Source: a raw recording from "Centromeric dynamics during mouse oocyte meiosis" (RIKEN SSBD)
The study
The collection contains confocal time-lapses of mouse oocytes in meiosis, made to follow SUMO, PIAS ligases, Sgo2 and PP2A at centromeres, and centromeric cohesion.

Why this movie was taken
It is one of several similar recordings of oocytes expressing Sgo2-SunTag, made to follow Sgo2 over time. No drug or other treatment is stated, and the genotype and the stage at the first frame are not recorded. Left panel: green is Sgo2-SunTag, magenta is H2B-mCherry (chromosomes), as a maximum projection of 10 planes 2.5 µm apart. Right panel: transmitted light, middle plane only. The field is 30 µm (0.085 µm per pixel), so only part of the cell may be seen. There are 141 frames about 2.1 min apart, from 0 to 293.9 min; 6 are missing and black. Depth is flattened and coarsely sampled, so overlapping signals may not be at the same height. Jumps of the whole field are probably microscope re-centring. Images are smoothed (gamma 0.8) with one fixed contrast per channel; bleaching is uncorrected, and a weak channel can show mostly background.

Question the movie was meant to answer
Where is Sgo2-SunTag signal relative to the chromosomes, and do its position and intensity change as the oocyte goes through the recorded period of meiosis?

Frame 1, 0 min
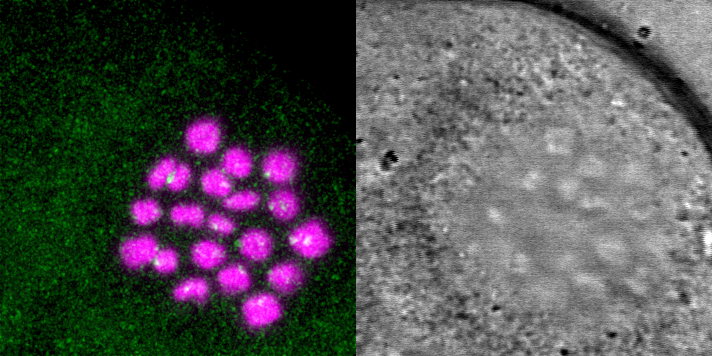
A mouse oocyte in meiosis must separate homologous chromosomes in the first division while keeping sister chromatids joined for the second. In other work, arms lose the cohesin subunit Rec8 to separase at anaphase I, while Sgo2 at the centromeres recruits PP2A, which keeps Rec8 dephosphorylated and resistant to cleavage. This experiment asks where Sgo2 sits on the chromosomes and whether it is redistributed or lost as meiosis proceeds. SunTag normally makes a protein visible by binding many fluorescent antibody fragments, so the diffuse signal may include unbound reporter as well as Sgo2.

The oocyte has already condensed its chromatin and apparently broken down its nucleus: H2B-mCherry marks about twenty compact, separate bodies, and transmitted light shows no nuclear rim or nucleolus. They lie in an organelle-poor zone, probably the spindle region, near the cortex. Their number, compactness and even spacing in a disc about 18 µm wide fit bivalents in late prometaphase or on a metaphase I plate viewed along the spindle axis, but metaphase II dyads cannot be excluded from one projection.

Sgo2-SunTag is faintly diffuse in the cytoplasm and concentrates into small foci on or beside most of the chromosomes, probably at centromeres. The foci differ widely in strength; the clearest lies between two adjoining chromatin lobes.

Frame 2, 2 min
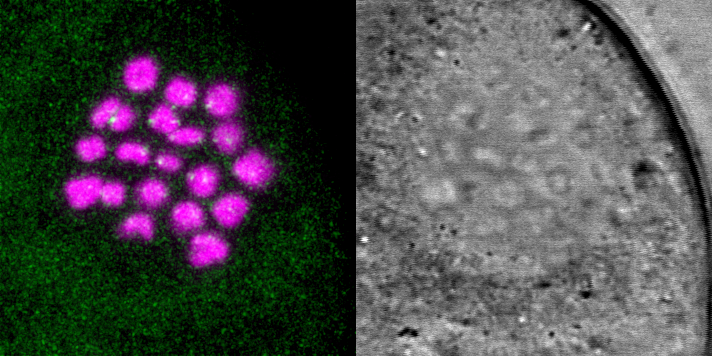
The chromosomes hold the same arrangement over these two minutes. The whole set shifts together with the cortex, so this is re-centring rather than transport through the cytoplasm, and each H2B-mCherry body keeps its neighbours. None has separated. Such stable, even spacing across a disc suits bivalents held on a metaphase I plate seen nearly face-on better than chromosomes still searching for attachment, although a projection cannot show how thin the disc is. The only local change is slight: one chromosome at the edge of the group, away from the nearest cortex, now looks more notched, probably because it tilted and presents two lobes differently in projection.

Sgo2-SunTag stays with its chromosomes. The focus between the two adjoining lobes persists, as do fainter ones on the small central chromosome and on most of the others. Signal that travels with the same chromosome, and that stands above the cytoplasmic speckle on about three-quarters of them, is unlikely to be noise and supports Sgo2 bound at particular sites, probably centromeres. Individual weak spots still fluctuate, so neither gain nor loss can be claimed.

The organelle-poor zone also persists around the chromosomes and fits the territory of a spindle.

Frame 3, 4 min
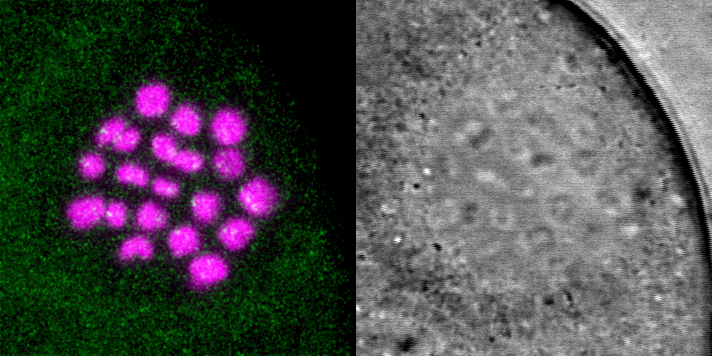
The chromosomes keep their evenly spaced arrangement, as expected of a metaphase I plate seen nearly face-on. Most of their movement is shared with the cortex, which fits re-centring again, but the group also seems to turn as a unit by about 3–4 degrees, with neighbours kept. Slight rotation of the spindle or of the whole oocyte could do this; one interval cannot separate them. Within the group, a compact central body now looks elongated and lies nearly end to end with its neighbour. It probably tilted, as a chromosome does when microtubules or neighbours shift it.

The Sgo2-SunTag focus between the two adjoining lobes, clearest earlier, is now weak, as is the one on the small central chromosome. The spot at the edge of a chromosome on the cortex side of centre persists, another small chromosome shows one, and most chromosomes still carry some focal signal. With planes 2.5 µm apart, tilting could dim small foci, so this is not evidence of Sgo2 release.

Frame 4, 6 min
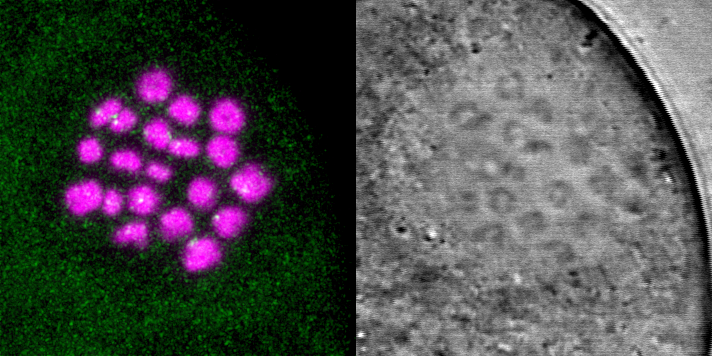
Sgo2-SunTag is again clear at the two adjoining lobes: two foci lie at or beside their junction and another, fainter one on the outer side of one lobe. A return within about two minutes makes loss at 4 min unlikely. More probably the centromeric Sgo2 stayed bound while a small tilt or change of height took it out of the sampled planes, so the case for stable binding recovers. Single foci also stand out on one chromosome near the centre of the lower group and at the edge of another toward the cortex, while the edge spot tracked at 4 min has faded. This exchange between chromosomes shows no general gain or loss.

Nearly every chromosome is now outlined as a small ring in the single transmitted-light section. About twenty bodies can share one focal plane like this only if they lie in a thin layer, which supports a metaphase I plate seen face-on. The chromosomes keep their neighbours; the end-to-end central pair is now more clearly separate, and the notched chromosome shows a different outline, consistent with local tilting. Shared movement with the cortex again fits re-centring.

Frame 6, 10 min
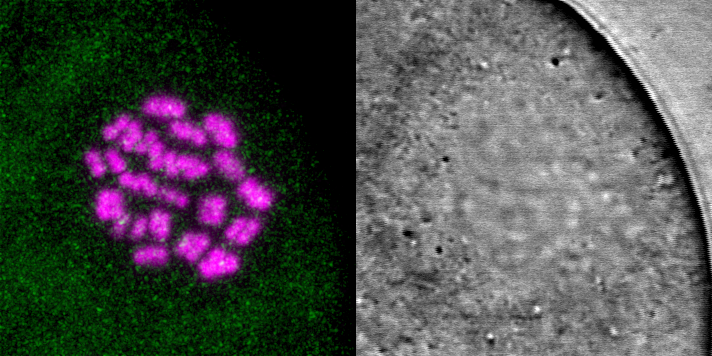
The oocyte has probably begun separating its chromosomes. At 8 min two small H2B-mCherry bodies, one at the far edge and one in the lower group, resolve into paired halves; by 10 min both gaps are wider and most of the set is elongated or bilobed, largely along a shared direction. With about twenty starting bodies, this fits homologs parting in anaphase I on a spindle seen nearly end-on, so only a little of the displacement shows. Tilting of the whole spindle could also lengthen bivalents together, but explains the progressive splitting less easily. Chromosomes also fade from the transmitted-light plane, consistent with leaving it, though focus may have shifted.

Sgo2-SunTag remains as a focus on one lower small body and faintly elsewhere, while the adjoining-lobe foci weaken by 10 min. Far fewer bodies now carry a focus that stands out from the cytoplasm, and the cytoplasmic signal itself is unchanged, so general dimming is not the cause. Movement out of sampled planes could still explain it, so centromeric release is not established.

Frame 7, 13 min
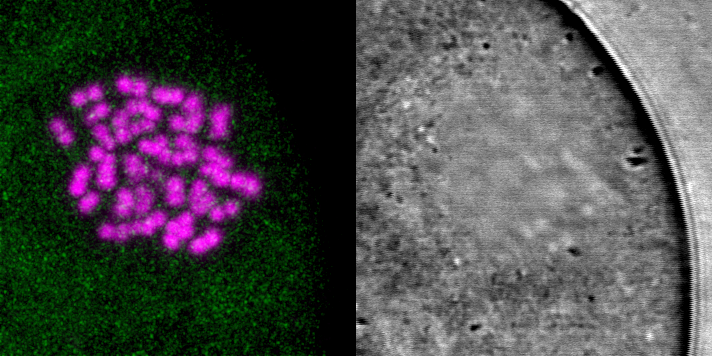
The oocyte is now very probably in anaphase I. The roughly twenty compact H2B-mCherry bodies have become about thirty-five smaller, mostly bilobed ones within about two minutes, too many for tilting of intact bivalents to explain easily. Two sets of homologs, about forty dyads in all, probably overlap in projection as spindle forces draw them apart, mostly in depth. The group is only slightly wider, and the old neighbour relations are largely lost, so individual partners cannot be matched. The speed fits abrupt loss of arm cohesion across the set, presumably by separase. The paired lobes may be sister chromatids still joined at centromeres, though overlap can mimic this.

Sgo2-SunTag shows no strong focus: the one on the lower small body is no longer evident, and only faint spots remain on a few chromosomes. The strongest foci have lost about half the contrast they had at 6 min while the cytoplasmic and H2B signals are almost unchanged, so bleaching or a general loss of focus is unlikely. Sgo2 is therefore probably leaving the centromeres as anaphase starts; in other mouse oocytes most endogenous Sgo2 is displaced at exit from meiosis I (PMC12436617). Small foci falling between sampled planes could still contribute.

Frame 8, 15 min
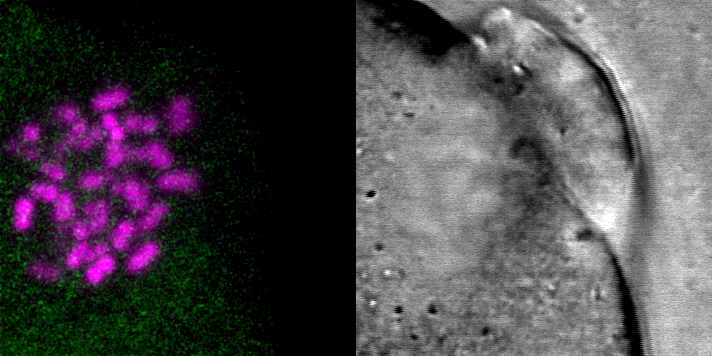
The oocyte probably continues anaphase I, and the first sign of polar body formation may be appearing. H2B-mCherry now marks about 25 bodies, fewer and better spaced than at 13 min, many of them bilobed rods, with dimmer ones at the margins. One set of homologs has probably moved out of the sampled depth while most of the other remains; chromosomes would not vanish otherwise. Re-centring in height could also drop one set.

Next to the chromosomes, transmitted light shows a clear, lens-shaped compartment bounded on the oocyte side by a thin line. It could be a protruding polar body with its furrow, since anaphase spindles induce cortical protrusion in other oocytes. No chromosomes are clearly inside it, and its sudden appearance with the re-centring suggests that focus partly revealed it. A pre-existing polar body, which would make this meiosis II, remains possible, though bilobed bodies favour dyads.

Sgo2-SunTag still shows only specks little above background on the chromosomes. The cytoplasmic signal falls abruptly by about a third with the re-centring, so the sampled depth has probably changed; foci missing from now on are weaker evidence of Sgo2 loss than the fading before it.

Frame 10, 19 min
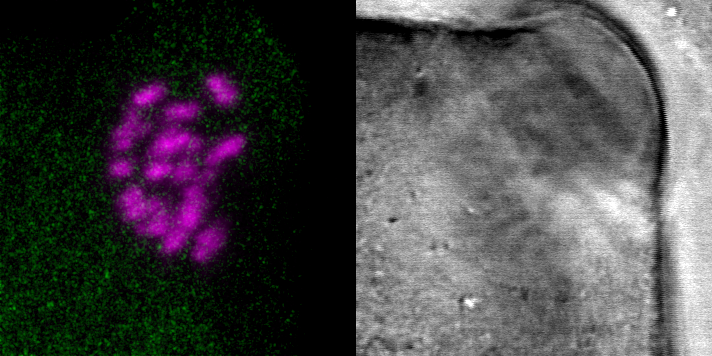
The oocyte is probably in late anaphase I with polar body extrusion under way. By 17 min the cortex beside the chromosomes forms a rounded lobe with a cleft at its base, and at 19 min a broad dome stands there, with faint Sgo2-SunTag cytoplasm extending into it. This strengthens the case for a protrusion induced by the spindle, probably with an actomyosin furrow closing around it. The cleft is less sharp at 19 min, more likely because focus shifted than because the furrow regressed, so completed cytokinesis cannot be claimed.

H2B-mCherry now marks roughly 16–18 resolvable bodies in a curved, narrower group, close to the twenty dyads of one homolog set. The other set has probably left the sampled depth. The narrowing fits compaction or turning of the set, but whether it belongs to the oocyte or the polar body is unclear.

No distinct Sgo2-SunTag focus returns on these dyads, which weakly favours reduced centromeric Sgo2 since metaphase, although out-of-plane foci remain possible.

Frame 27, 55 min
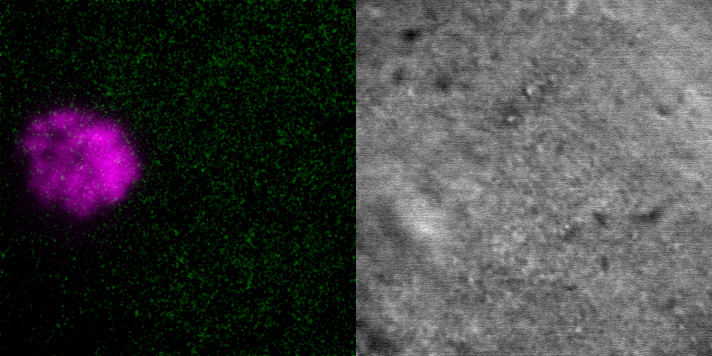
The oocyte extrudes a broad lobe and probably divides, then passes into telophase I as one homolog set gathers into a single mass. At 21–23 min the dome swells to about 31 µm across its base, with a cleft at each side, and the H2B-mCherry dyads lie within its outline. From 27 to 34 min a new line runs on the oocyte side of the chromosomes, probably the furrow or the new cell boundary. The set in view has therefore probably gone into the extruded cell, which is large for a first polar body; completed cytokinesis is not shown.

The dyads lie close together as roughly parallel rods by 31 min, most boundaries have blurred by 42 min, and by 48–55 min they form a smoother body about 10 by 8 µm. In other mouse oocytes, this interkinesis begins about 40 min after anaphase I starts, with partial decondensation and no nucleus described (PMC6680117), and the timing here is similar. No nuclear rim or nucleolus is evident. Parallel streaks in transmitted light at 27–34 min overlie the rods, so they are probably at least partly the chromosomes themselves; midzone microtubules cannot be told apart.

Sgo2-SunTag shows no foci on the chromatin: specks there are no more frequent than in the cytoplasm. This further favours reduced centromeric Sgo2, although crowding and the dimmer signal at this depth could hide a remnant.

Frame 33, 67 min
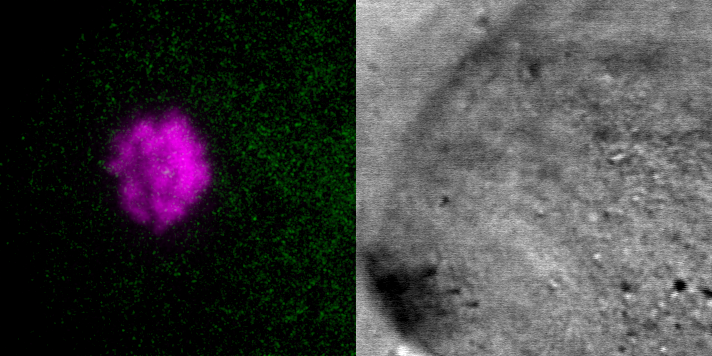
The chromosomes stay in one interkinesis clump, which keeps its size while its outline becomes more uneven. The H2B-mCherry mass measures about 10 by 8.5 µm throughout; a short tip, probably a chromosome arm, projects from one end at 59–61 min, and by 67 min ridges and grooves run along the mass. Dyads loosening towards a meiosis II spindle could begin this way, as could rotation of a flattened clump. Retained dense lobes, a slowly brightening chromatin signal and no nuclear rim weaken the case for nuclear formation.

The cortex returns to view and moves with the chromatin, so the displacement is mostly drift or re-centring. The chromatin lies in an organelle-poor, rounded zone beneath the cell edge, beside more granular cytoplasm. No new furrow separates the two, so this set and this cytoplasm appear to share one cell, probably the extruded one.

Sgo2-SunTag is more evident in the granular cytoplasm than over the chromatin; the few specks on chromatin, including one near its centre at 67 min, do not persist, so centromeric return is not shown.

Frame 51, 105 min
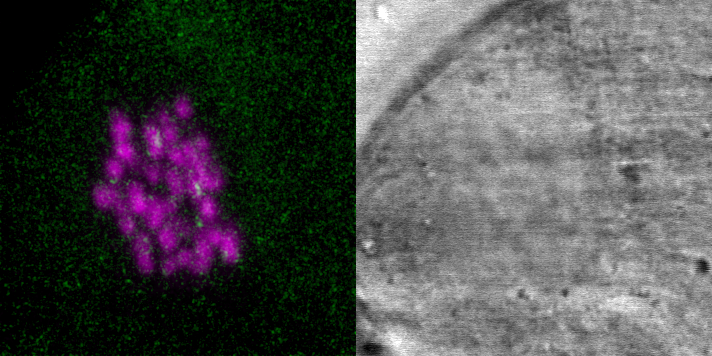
The cell has very probably entered prometaphase II, with its dyads coming apart again without an interphase nucleus. The H2B-mCherry clump changes little until 80 min, frees short chromosomes at one end by 86 min, loosens by 92 min and then opens quickly, covering about 10 by 15 µm at 105 min. About twenty or more rods and paired lobes now show, fitting one homolog set with sister chromatids still joined. Microtubules of a forming meiosis II spindle probably pull them apart, as high Cdk1 activity keeps chromatin condensed. The start, about 80 min after anaphase I onset, matches other mouse oocytes, where completion of the first division and interkinesis each take about 40 min (PMC6680117). This argues against the nuclear formation I kept open. It does not identify the cell, because the set in a large polar body could also disperse.

Sgo2-SunTag reappears as one focus between neighbouring chromosomes at 99 min, then as several at 105 min, including a short doublet on one chromosome. The strongest foci double in contrast while the cytoplasmic signal stays level, so a change of depth or brightness is an unlikely cause. Centromeric Sgo2 is probably reloading, perhaps recruiting PP2A, although spreading could also unmask retained protein. Most dyads still show no clear focus.

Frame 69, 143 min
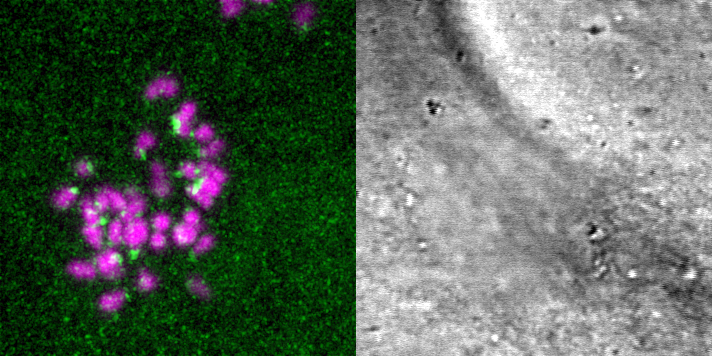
The chromosomes separate widely as prometaphase II probably continues, and Sgo2 becomes clearly concentrated at their ends. The loosened H2B-mCherry group opens by 118 min and scatters over much of the field by 136 min, forming no plate. From 126 to 136 min several rods string out end to end along faint streaks, probably spindle fibres, as expected of microtubule forces without stable alignment.

A second set enters the field from about 122–126 min on the far side of a cell boundary, and by 143 min it fills the view while the first has left. These are probably the two anaphase I sets, now in separate cells. The first set's cell has an edge with a radius near 30 µm, against about 38 µm for the oocyte at the start, so the division produced no small polar body and size does not reveal which cell is the oocyte.

Sgo2-SunTag foci sharpen from 118–124 min and by 136 min cap single rods at one end, as expected for telocentric mouse centromeres. The first set does this while its cytoplasmic signal barely changes until about 126 min, and the second set carries foci of similar peak strength in the same frames, which supports reloading in both. The still higher signal at 143 min comes with a doubled cytoplasmic signal, so that last rise probably reflects depth or position.

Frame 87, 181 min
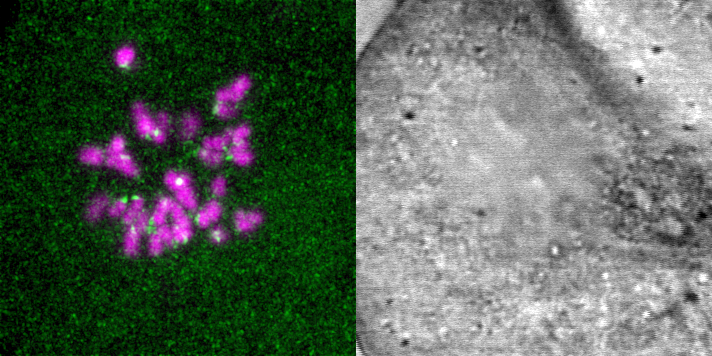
The chromosomes probably continue prometaphase II, now arranging around a shared space instead of only scattering. Between 149 and 162 min the H2B-mCherry bodies spread around a nearly chromatin-free centre. By 174 min many are elongated, and Sgo2-SunTag sits on the inward-facing ends of several rods at the rim. In other mouse oocytes, prometaphase chromosomes form such a belt around the young spindle, centromeres toward microtubules and arms outward; the spindle itself is unlabelled here. By 181 min most outliers have rejoined or left view and the ring is less regular, with no convincing plate. Tilting or partial congression could explain this. In other oocytes congression in the second division takes about 70 min (PMC6680117), so a plate would be due by now if this set started when its sister set did.

Sgo2-SunTag persists at chromosome ends and between adjoining bodies to 181 min, on nearly every body that can be resolved at 174 min. Its strength holds while the cytoplasmic signal stays level, supporting sustained centromeric loading in this set.

Cell edges appear on both sides of this group's compartment, making a polar body possible, though ownership remains unresolved.

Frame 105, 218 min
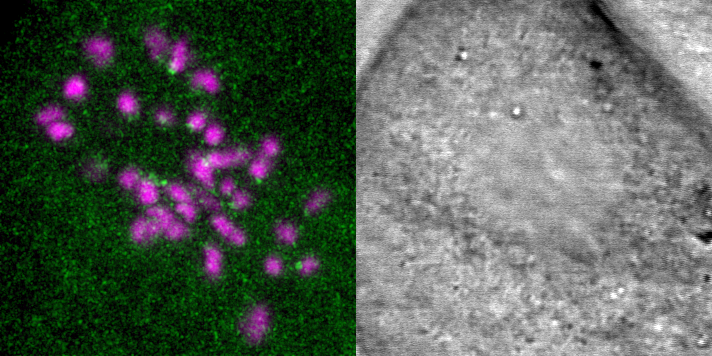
The chromosomes move farther apart instead of aligning, so prometaphase II is not yet resolving into metaphase. The H2B-mCherry group spreads from about 18 to nearly 30 µm long, mainly along one diagonal, with outliers at both ends and no plate. An organelle-poor oval with faint streaks lies among them from 199 min, probably the spindle, so weak congression or a disorganised spindle could scatter them. The loss of the ring weakens my belt reading at 181 min.

About 30 bodies or lobes show, many short and single. Some dyads may have lost sister cohesion early, or rods may be lobes of intact dyads. Two mixed sets are unlikely, because the other set was seen across a cell boundary. Projection cannot decide.

Sgo2-SunTag foci stay sharp from 187 to about 208 min on rod ends and between end-to-end bodies. By 214–218 min the strongest are about a fifth fainter and fewer bodies carry a clear focus, while the cytoplasmic signal is unchanged. Partial loss of Sgo2 fits this, as could local changes of depth; simple bleaching fits less well.

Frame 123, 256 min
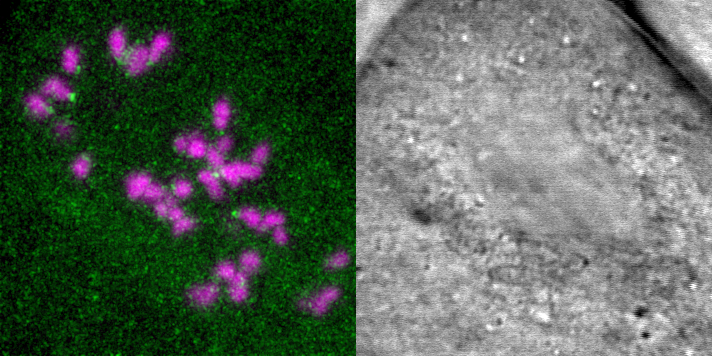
The chromosomes sort into three loose groups without forming a plate: some gather around the middle of the probable spindle while others collect beyond its two ends. From 244 to 256 min gaps open in the H2B-mCherry group, which spans about 30 µm, and the organelle-poor oval appears longer along the same axis, with the central cluster over it. The slow, uneven separation argues against anaphase II, when cohesion is normally lost abruptly across the set. More likely, chromosomes attached to one pole are drawn there without opposing pull, as happens to single chromatids scattered after experimental cohesion loss in other mouse eggs (PMC9858517); intact dyads with faulty attachments could look similar.

Sgo2-SunTag foci stay at rod ends throughout, with a sharp one at 256 min, so centromeric Sgo2 is not lost. The strongest foci are nonetheless fainter on average than around 200 min and do not recover, while the cytoplasmic signal rises slightly, so the dimming at 218 min was probably part of a slow decline. In the far group nearest the rounded cortex, several foci face the oval, as expected if centromeres are attached there. If sisters have separated, visible Sgo2 alone was not enough to hold them.

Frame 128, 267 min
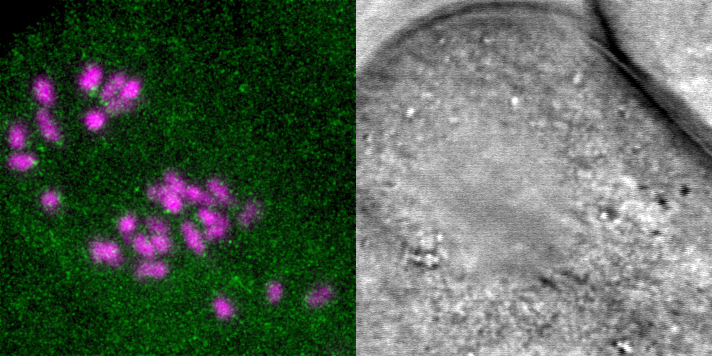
The chromosomes around the middle of the probable spindle are drawing into a loose band, while the sets beyond its two ends stay apart. From 258 to 262 min the H2B-mCherry bodies of two central clusters join side by side, and by 267 min about 15 form a broad belt roughly across the axis linking the end groups. This fits partial congression, but it does not show which kind of chromosome is in the belt: dyads pulled from both poles can align, and in other eggs most scattered single chromatids also return to the spindle equator within hours (PMC9858517). It is no proper metaphase plate. The thinning of the group farthest from the rounded cortex coincides with a field shift, so those chromosomes probably left view.

Near that cortex, Sgo2-SunTag is bright between clustered chromosomes at 262 min and runs along a brief end-to-end chain at 265 min, probably centromeres meeting as the bodies reorient. Foci are weaker at 267 min, which alone does not show release.

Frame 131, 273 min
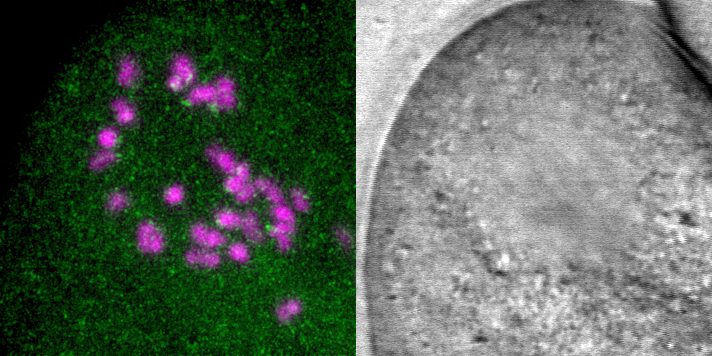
The chromosomes near the rounded cortex spread into an arc around one end of the probable spindle, while the central belt loosens. By 271 min Sgo2-SunTag sits on the ends of several H2B-mCherry rods that face into this arc, toward the organelle-poor zone, with their arms pointing outward. This is the clearest sign so far that centromeres are turned toward one pole, with microtubules probably holding them there and no effective pull from the opposite side. Chromosomes merely crowded against the cortex would not be expected to share that orientation.

In the belt, one compact body parts from its neighbours, its gap widening to a few micrometres by 273 min, and the others string into two uneven clusters. The partial congression I described at 267 min was therefore not progressing to a stable plate, though tilting could exaggerate the opening.

Sgo2 foci return at 269–271 min, so the weakness at 267 min was not release. They look paler again at 273 min, within the usual fluctuation. The thinning of the far group follows the field shift, so its loss is not biological evidence.

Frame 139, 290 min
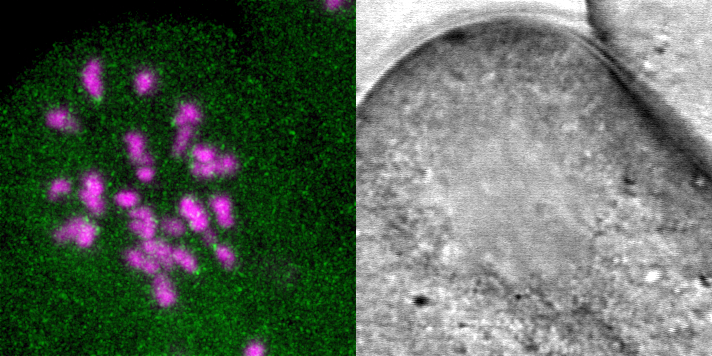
The chromosomes redistribute: the arc near the cortex thins into widely spaced rods and the central belt breaks up into single rods and small clusters across the probable spindle. One elongated H2B-mCherry body leaves the belt by 275–277 min and stays in the gap, and from 281–283 min others lie between the two groups, blurring their boundary. Such piecemeal movement fits unstable or one-sided microtubule attachments, and neither a metaphase II plate nor a synchronous anaphase II appears by 290 min. Rotation of the spindle could contribute by superimposing the groups. The arc's spreading makes its hold on one pole less stable than I implied at 273 min.

The far group comes back into view by 275–281 min as the field shifts, confirming that it had not been lost.

Sgo2-SunTag stays at chromosome ends. A rod nearest the cortex carries a sharp inward focus at 279–281 min, and a similarly placed one does at 288–290 min, so some centromeres still face the spindle. Fewer strong foci show at 283 and 290 min, within earlier fluctuation, so sustained Sgo2 release is not shown.

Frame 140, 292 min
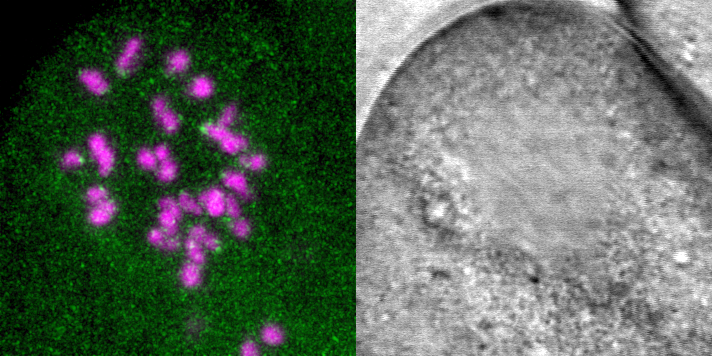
The chromosomes stay scattered across the probable spindle region, with neither a metaphase II plate nor a synchronous anaphase II. Beyond the shared field shift, individual H2B-mCherry bodies move unequally by about 1–2 µm. A small group collects in the gap between the cortical chromosomes and the remaining cluster, while bodies at the side of the spindle regroup. Unstable or one-sided microtubule attachments could cause such local movement, although tilting may contribute. The organelle-poor zone persists among them, so the spindle territory has probably not collapsed.

Sgo2-SunTag forms a sharp focus at the inward-facing end of one rod and another on the spindle-facing side of a small peripheral body; fainter foci mark chromosomes in the cluster. These support Sgo2 remaining at some centromeres and make the fewer strong foci at 290 min unlikely to be general release. If sister cohesion is already lost on some chromosomes, retained Sgo2 was not sufficient to preserve it, but this projection cannot distinguish separated chromatids from misaligned dyads.

